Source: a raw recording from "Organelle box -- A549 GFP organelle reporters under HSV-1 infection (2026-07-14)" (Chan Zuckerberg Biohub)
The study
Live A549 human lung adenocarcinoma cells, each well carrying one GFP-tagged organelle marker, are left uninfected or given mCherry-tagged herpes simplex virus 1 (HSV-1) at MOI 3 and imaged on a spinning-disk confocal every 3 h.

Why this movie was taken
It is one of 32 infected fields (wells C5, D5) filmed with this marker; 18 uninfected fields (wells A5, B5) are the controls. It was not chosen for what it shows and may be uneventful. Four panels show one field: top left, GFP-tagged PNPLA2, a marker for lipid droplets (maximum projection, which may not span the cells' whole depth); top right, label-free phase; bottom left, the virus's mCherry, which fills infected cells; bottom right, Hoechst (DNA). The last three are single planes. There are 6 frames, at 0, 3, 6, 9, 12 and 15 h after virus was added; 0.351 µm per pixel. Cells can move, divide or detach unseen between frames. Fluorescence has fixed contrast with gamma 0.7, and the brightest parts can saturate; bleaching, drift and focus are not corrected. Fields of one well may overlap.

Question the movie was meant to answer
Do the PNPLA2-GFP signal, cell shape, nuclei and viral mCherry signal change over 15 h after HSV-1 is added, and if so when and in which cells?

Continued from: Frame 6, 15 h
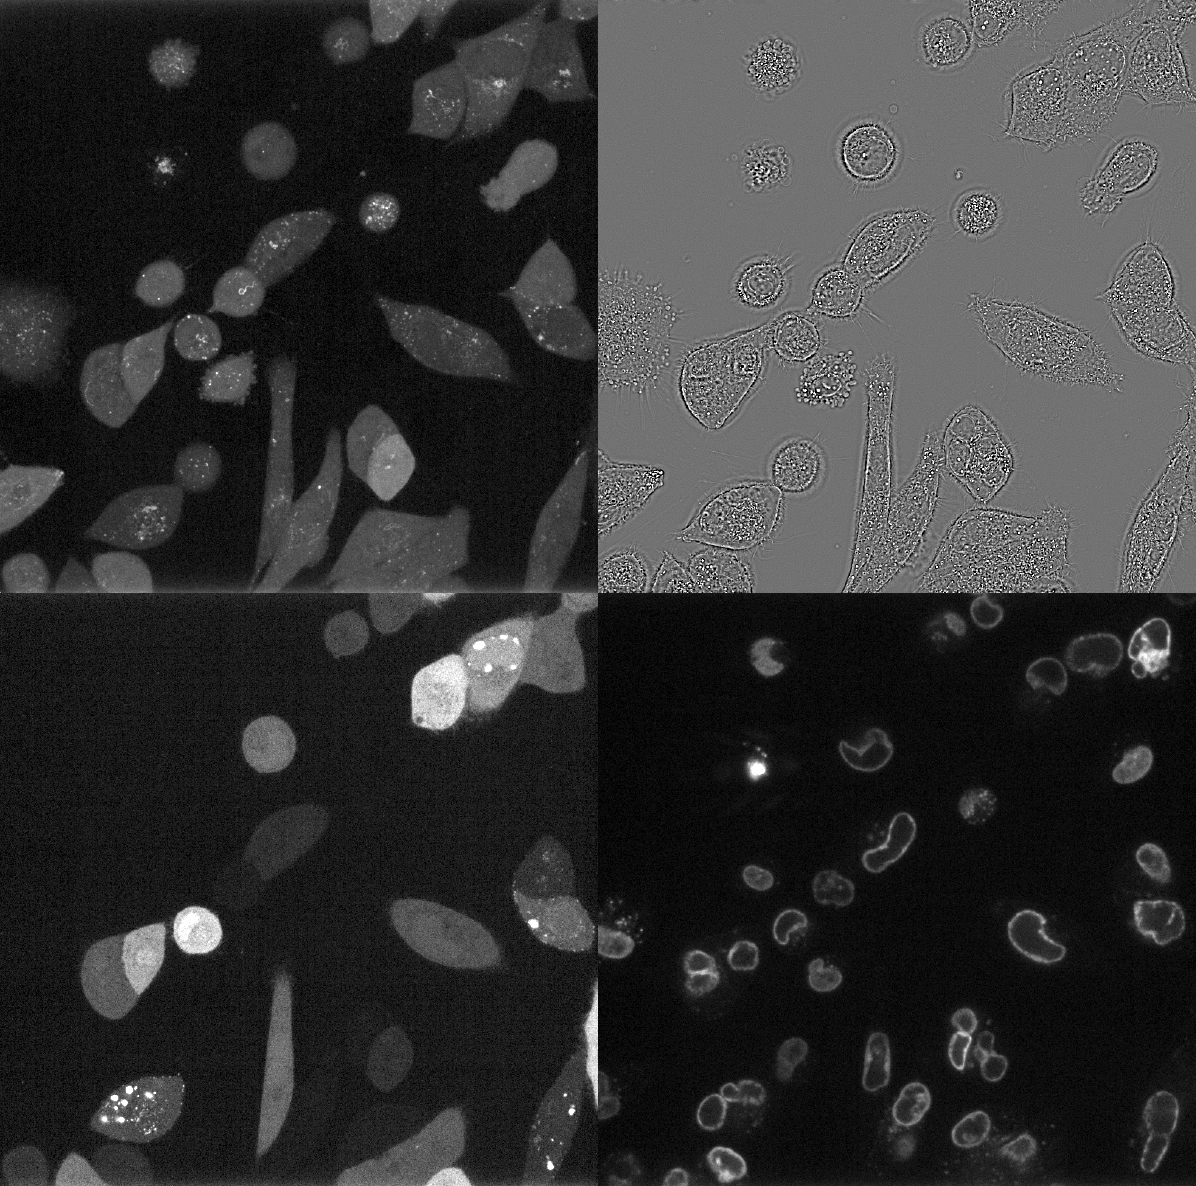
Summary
A549 cells store lipid in droplets, where PNPLA2 (ATGL) begins breaking down triacylglycerol. HSV-1 is known to deliver its DNA to the nucleus and express genes in waves, so mCherry marks established viral gene expression rather than entry.

At 0 h most cells were spread, PNPLA2 varied between cells, and some nuclei were already lobed or fragmented. By 3 h many cells had contracted without detectable mCherry, probably through early viral effects or inoculum stress, since uninfected fields spread instead. Three cells, plus one cut by the field's edge, were positive at 6 h and at least sixteen by 9 h; the signal strengthened and reached more cells through 15 h. This staggering probably reflects unequal viral dose or pace.

A few nuclei had Hoechst-poor centres at 6 h, and from 9 h many positive nuclei were reduced to Hoechst-stained rims, fitting replication compartments that displace host chromatin (PMC6832731). Around 12 h PNPLA2 clustered or formed strands in some infected cells. Several infected cells later re-spread, and there was no mass lysis by 15 h.

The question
Yes for mCherry, nuclei and cell shape; partly for PNPLA2. Viral mCherry is absent at 0 and 3 h, faint at 6 h, then rises at 9, 12 and 15 h in most but not all cells. Nuclei hollow mainly in positive cells: about 80% of the positive nuclei measurable at 9 and 15 h, against 4% or fewer in two uninfected fields, although no viral DNA marker confirms the cause. Cell cover falls from 47% of the field at 0 h to 31% at 6 h and 29% at 15 h, while three uninfected fields spread from 47–51% to 58–63%; two other infected fields also contract. Shape loss therefore goes with adding virus, but it precedes mCherry, includes persistently negative cells and partly reverses in infected ones, so it cannot be assigned to viral gene expression in each cell. PNPLA2 reorganises in some positive cells at 12 and 15 h, while the large infected spindle keeps dispersed puncta. Bright strands and clusters recur in other infected fields and were not seen in the uninfected ones. Detected puncta per cell area fall by about 25%, but by 30–36% in uninfected fields, so I see no virus-specific loss; bleaching may contribute.

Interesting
1. Nuclear hollowing does not track reporter level. The ovoid cell is only faintly positive at 9–15 h yet its nucleus is emptied, whereas the small round cell is over ten times brighter than it at 12 h with a partly hollowed nucleus. At 6 h at least two nuclei look hollow before mCherry is detectable. Viral genome replication and reporter expression may vary independently. Moderately sure; test with ICP8 or EdU labelling, ICP4 staining and nuclear z-stacks.

2. mCherry spots appear by 6 h in the ring-bearing cell and enlarge or multiply in at least four cells by 15 h, near PNPLA2 clusters in at least one. They could be reporter aggregates, vesicles or viral assemblies. Sure of the spots, unsure of their identity; test with capsid and lysosome markers, matched z-stacks and an untagged-mCherry control.

3. The PNPLA2 mesh seems transient and early: one cell shows it while rounded and barely positive at 12 h, then loses most of it while re-spreading and brightening by 15 h. Infection may gather droplets or lipase-bearing membranes, or rounding alone may do so. Low confidence for this one cell and its 3 h gaps, moderate for a link with infection; test with faster imaging, a neutral-lipid dye and virus-free rounding.

